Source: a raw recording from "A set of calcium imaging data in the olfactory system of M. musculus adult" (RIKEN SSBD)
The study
Two-photon GCaMP imaging in living adult mice of olfactory sensory neurons and of mitral/tufted cell dendrites in olfactory bulb glomeruli, under controlled nasal airflow. Series vary airflow rate, odor, dilution, and periodic versus continuous airflow; each movie is one trial.

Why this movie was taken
It is one acetophenone 1:100 trial (odor and dilution inferred from the file label) in a tracheotomized mouse expressing GCaMP3, brighter when calcium rises. The cells are inferred to be mitral/tufted dendrites in glomeruli. Artificial sniffing is about one cycle per 0.6 s (inferred). Odor lasts 12 s; onset is not recorded and is put at about 55 s, so offset near 67 s. Both panels show the same 330 x 24 µm strip, 0.66 µm per pixel. Top: fluorescence, gray. Bottom: dF/F against the 48-53 s mean: black no change, red +30%, yellow +80%, white +150% or more (clipped), blue -25%, cyan -50%. Frames are 0.095 s apart, each the mean of 3 scans, covering 48.0-75.9 s of an 81 s recording. The dF/F is blurred by 4 µm; motion and bleaching are not corrected.

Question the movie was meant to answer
Does fluorescence change around the odor period, where along the strip, with what time course, and is there any modulation at the sniff rhythm?

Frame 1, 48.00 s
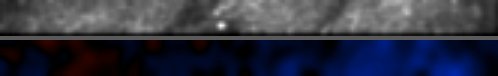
The mitral and tufted cells, the bulb's output neurons, are probably at rest here, before odor. Each typically sends an apical dendrite into one glomerulus, where its tuft receives glutamate from sensory axons that share one odorant receptor. Periglomerular and short-axon cells shape that input, so calcium in a tuft reflects both receptor drive and local inhibition. The strip probably crosses three neighbouring glomeruli: GCaMP3-filled neuropil forms three broad patches, each near the 50-100 µm typical of mouse glomeruli, separated by two oblique dark gaps that may be periglomerular borders or vessels. A compact bright spot beside the first gap could be a cell body or a thick process seen end-on.

Because the tracheotomy separates breathing from nasal airflow, the experimenter sets the sniff. The trial asks which glomeruli acetophenone recruits or suppresses, and whether their calcium follows each 0.6 s cycle. Airflow alone can drive sensory neurons in other work, so resting calcium need not be flat.

Now, tufts in the glomerulus beyond the second gap and part of the middle one sit modestly below their own 48-53 s mean, while the first is near its mean. That could be a trough of sniff-locked or spontaneous activity, but slight tissue movement could also produce it, and one frame cannot decide.

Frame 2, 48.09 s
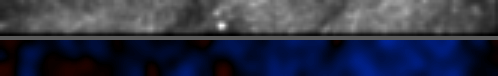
The resting state has barely changed in these 95 ms, about a sixth of a sniff cycle. Tufts in the glomerulus beyond the second gap still sit modestly below their 48-53 s mean, and the shallow deficit now covers the middle glomerulus more evenly. The first glomerulus stays a patchwork around its mean.

Because the deficit in the far glomerulus holds across two frames and spans most of its neuropil, single-frame noise is a less likely cause. GCaMP3 calcium signals usually take hundreds of milliseconds to decay, so a real trough between bouts of sensory input would be expected to outlast one frame, but a small focus shift could persist just as well. The compact bright structure beside the first gap keeps its position, which argues against a large sideways movement but not against a slight change in depth. Its small rise above its mean is no larger than the surrounding flicker, so I would not call it activity.

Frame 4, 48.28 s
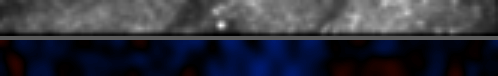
Tufts in the glomerulus beyond the second gap have recovered from their deficit in about 0.2 s, while the middle glomerulus stays below its mean. The far glomerulus's deficit was already shallower midway, and its neuropil now lies near its mean, slightly above it in the part nearest the gap. The first glomerulus remains close to its mean.

A rise this fast fits GCaMP3 reporting a small burst of calcium entry. Because tufts in one glomerulus share sensory input and, in other work, are electrically coupled, they would be expected to rise together and independently of their neighbours. With odor not yet due, the drive could be airflow on sensory neurons or spontaneous bursting, perhaps by external tufted cells.

Movement remains a rival: fine bright structures in the far glomerulus also look different, which could mean a few active processes or a slight depth change. A sniff-locked signal should repeat about every 0.6 s; one rise cannot show that.

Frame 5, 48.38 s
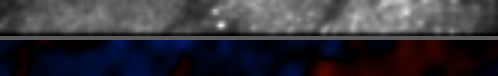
Tufts in the glomerulus beyond the second gap keep gaining calcium: neuropil that had only returned to its mean now sits modestly above it across much of the patch. The middle glomerulus has begun to recover too, its deficit shrinking to almost nothing roughly 0.1 s after its neighbour's. The first glomerulus does not join in and has slipped slightly below its mean in patches.

This staggered order would suit glomeruli receiving different receptor input, since airflow-driven sensory neurons differ in latency and strength, with local inhibition perhaps adding delay. The changes are small, though, and the first glomerulus's dip is close to flicker. Unequal changes make a uniform brightness fluctuation unlikely, but a slight tilt or depth shift could still raise one end and lower the other. The strongest rise lies at the edge of the second gap, where tissue movement would most easily mimic calcium. If sniffing drives this, the far glomerulus should fall and rise again within about 0.6 s.

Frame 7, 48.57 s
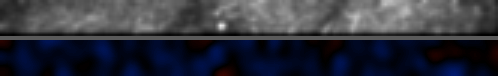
Tufts in the glomerulus beyond the second gap have lost their small rise: their neuropil was already back near its mean about 0.1 s after the last note and is now patchily just below it. The other two glomeruli also sit about 3% below their means, so no glomerulus stands out as active.

The far glomerulus has thus gone from about -9% to +3% and begun to fall again within 0.6 s, the cycle length expected if airflow drives sensory neurons and, through them, the tufts. One small excursion is not a rhythm, however. Its fall is gradual, some 5% over 0.2 s, and GCaMP3 can dim on that scale once calcium entry stops (decay near 0.2 s in beating heart cells, PMC4630588), so the speed does not argue against calcium. The middle glomerulus, which had climbed from about -9%, keeps most of its recovery while its neighbour declines. That favours glomeruli with their own timing over a uniform brightness change, though slight tilting of the tissue is still possible.

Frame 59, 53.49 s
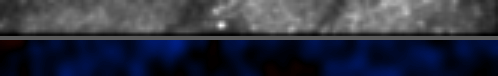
Tufts in the middle and far glomeruli have kept their resting level over these five seconds, but their calcium rises and falls around it by about 5% either way, in a cycle of 0.6 s. Both are now back slightly below their means, after the far glomerulus rose first to about +10%, the middle one followed about 0.1 s later to +7%, and both fell within roughly 0.3 s. The first glomerulus follows the same rhythm at roughly a third of the size.

The same order appeared in the first cycle, so the stagger is a regular feature, averaging somewhat under 0.1 s. With odor not yet due, the likely drive is airflow: in other work, patterned air alone activates about half of glomeruli, to differing degrees (PMC13116878). With slow artificial inhalation, clean air drove about a tenth of superficial tufted cells and none of the mitral cells tested (PMC6597857), so tufted dendrites may carry much of this rhythm. Receptor type, position in the nose and local inhibition could explain why the glomeruli differ.

Breathing movement could have a similar period. But the compact structure beside the first gap stays in place to within about 0.3 µm, and the peaks fill whole glomeruli, which favours calcium over movement.

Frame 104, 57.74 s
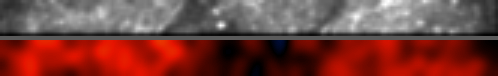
Mitral and tufted tufts have begun a strong response, probably to acetophenone, and the glomeruli joined it in sequence. The first glomerulus left its resting level at about 55.5 s and reached +30% within 0.4 s, while far tufts gave only their usual weak pulse and dipped. Far tufts joined on the next airflow cycle, at about 56.05 s, and two pulses later reached +40%. A one-cycle delay would suit receptors that are less sensitive, or sit where the odor arrives later. The first glomerulus built up to about +50% near 57 s.

Both pulse with the airflow on a raised level, the first glomerulus peaking 0.1-0.2 s after the far one. It now stands at +25% and far tufts at +19%, near the bottom of the cycle, so calcium no longer empties between puffs.

The middle glomerulus responds too, pulsing to more than +20% between 56.2 and 57.4 s before sinking to about +5%. Scattered light may contribute, since the dark gap beside the first glomerulus also brightened by 15-20%, but two small structures within it brightened more than their surroundings, probably active dendrites or juxtaglomerular cells. Movement explains the response poorly: the compact structure keeps its place within about 0.3 µm.

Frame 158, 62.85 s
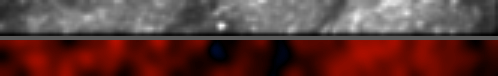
Mitral and tufted tufts are adapting, probably while acetophenone is still flowing. The first glomerulus, which still peaked near +45% at 58.1 s, has swung only between about +7% and +17% since 61 s. Far tufts fell from peaks of +40% to between +16% and +25%, with troughs near +5%. In other work, calcium-calmodulin feedback on the transduction channels adapts sensory neurons (PMC12549891), and habituation after prolonged odor traces mainly to the periphery, because stimulating the nerve still evokes full responses (PMC4585128). Periglomerular inhibition of glutamate release could add to it. Bleaching alone should not dim the first glomerulus so much more than the middle one.

The airflow rhythm survives the decline, but its size shrinks along with the raised level: the first glomerulus pulsed through some 17% at its height and now through about 7%. Its delay behind far tufts has shortened from about 0.13 s towards 0.07 s, as weaker input probably builds and clears faster.

The middle glomerulus has lost its early rise and is back to cycling about its mean, from roughly -5% to +5%, much as before odor. Its response was therefore the briefest of the three, and these troughs need no extra inhibition.

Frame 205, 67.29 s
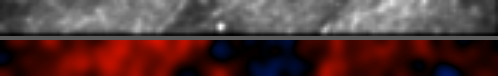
Mitral and tufted tufts still respond on every airflow cycle, and from about 61 to 66.8 s they held a plateau. Far tufts peaked at about +15% to +25% and sank to near +4%; the first glomerulus moved between roughly +7% and +15%. Calcium clearance and receptor recovery between puffs probably balance desensitization, although cycles vary. Continued bleaching would have lowered the plateau.

The first glomerulus has just broken away from it. From about 66.8 s it climbed to +20% at 67.1 s, its highest peak for over six seconds, and then held +16% in the following trough while far tufts fell to +7%. The far glomerulus shows no matching increase, so a general rise in airflow or illumination is unlikely. Estimated odor offset is only just reached; whether this is a response to odor ending or one strong cycle cannot yet be told.

The middle glomerulus reached about +10% in this last cycle and otherwise moved between about -5% and +5%, no deeper than at rest. Gain on one side of the compact structure and loss on the other have persisted for several seconds, strongest in the troughs. They fit a slow tissue drift of about half a micrometre, plus a little movement with each cycle, so local changes there should not be read as inhibition.

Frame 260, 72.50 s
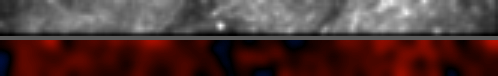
Mitral and tufted tufts went through opposite changes as acetophenone probably ended. The first glomerulus responded a second time: its pulses reached about +31% at 67.7 s and still +28% at 68.8 s, with troughs near +17%, then declined to about +13% by 70.5 s. Over the same cycles far tufts lost their odor response, from +16% peaks to about +3% by 68.7 s, with troughs near -7%. A fall in one glomerulus beside a rise in its neighbour, timed near the estimated offset, suggests an off response. In other work, mitral and tufted dendrites show distinct, often opposite patterns after odor, perhaps through release from inhibition (PMC13066794). Altered airflow or odor distribution at valve switching could also do it.

Both are now nearer rest. The first glomerulus cycles between about +1% and +12%. Far pulses regained about +12% from 71.7 s, which suggests that whatever depressed them has eased. The two now climb almost together, so the first glomerulus has lost most of the lag it had early in the odor.

Middle tufts were lowest between about 69 and 71.6 s, with troughs of -8% to -10%, then recovered partly, still just behind far tufts. That recovery argues against bleaching; inhibition, reduced input or slight movement remain possible.

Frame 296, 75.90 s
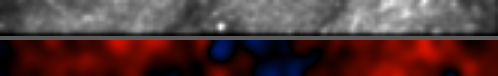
Mitral and tufted tufts have settled into a rhythm rather than returning further toward rest: about 9 s after the estimated odor offset, far tufts still peak near +9% to +16% and the first glomerulus near +5% to +13%, both emptying almost to baseline between peaks. The rhythm itself is only slightly larger than before odor, within the spread between cycles; what remains is chiefly a level raised by about 5% in both. Lingering acetophenone or a lasting change in sensory or inhibitory gain could hold it there. A later offset remains possible, but bleaching would lower the level instead.

Timing varies between cycles. In one late cycle far tufts peaked while the first glomerulus was still low, and it followed 0.1-0.2 s later; on average it lags by about 0.06 s, much as at rest.

Middle tufts swing between about +7% and -7%, the same size as before odor, and are only now recovering, just after their neighbours. Their resting airflow response has therefore outlasted both the brief odor response and the later dip, so ongoing inhibition is not needed to explain these troughs. Some gain and loss persist beside the compact structure, as expected from the small tissue drift.

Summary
Mitral and tufted tufts probably receive glutamate from receptor-specific sensory axons, shaped by local inhibition; GCaMP3 reports the resulting calcium. Before odor (48-55.4 s), far and middle tufts cycled by about 5% either way every 0.6 s, the middle lagging by about 0.07 s, and the first glomerulus followed more weakly. At about 55.5 s first-glomerulus tufts rose abruptly, probably on acetophenone arrival, reaching about +50% near 57 s. Far tufts joined one airflow cycle later, at about 56.05 s, and pulsed to about +40%. Middle tufts also pulsed, to just over +20%, for about two seconds. Responses declined until about 61 s, consistent with adaptation, then held a plateau to about 66.8 s.

From about 67 s the first glomerulus responded again, to about +30%, outlasting 69 s, while far tufts lost their response and fell slightly below baseline in the troughs. By 72-75.9 s both pulsed to about +5-16% and nearly emptied.

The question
Fluorescence clearly changes around the estimated odor period, in all three glomeruli. The first has an early onset, adaptation and a second rise near expected offset; the far one starts a cycle later, holds a pulsing plateau to about 67 s and then drops; the middle one responds only briefly.

Modulation near 0.6 s is present before, during and after odor, with a period of 0.59-0.62 s in all three glomeruli. Sniff locking is likely but unproven, because there is no airflow trace. Tissue drift of about half a micrometre is slow and small; movement within cycles is smaller, and mainly limits reading around the compact structure. Bleaching explains little, since the middle and far glomeruli recover late. A single trial without an odor-valve record leaves odor causality inferred.

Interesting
1. The first glomerulus responds again about 11.5 s after onset, just as far tufts lose their response. The opposite changes are clear; the cause is not. Off responses that invert the odor pattern occur in mitral and tufted dendrites (PMC13066794), and release from inhibition, or airflow changing at valve closure, could produce this one. Record valve and flow, vary odor duration, include blank-air trials, and image sensory axons.

2. The glomeruli are recruited one after another: first at 55.5 s, far one airflow cycle later, with a short-lived middle response. The order is secure in this trial; sensitivity, nasal position or inhibition could set it. Scattered light may add to the middle response. Vary dilution and sniff phase at onset, and repeat trials.

3. About 9 s after estimated offset, both responders remain about 5% above baseline, while the middle glomerulus, after a dip of -8% to -10% near 69-71.6 s, cycles as before. The residual is small, and whether the first glomerulus's rhythm itself has grown is uncertain. Lingering odor or altered gain could explain it. Measure odor with a photoionization detector, record longer, add a calcium-insensitive marker, and block GABA receptors locally.

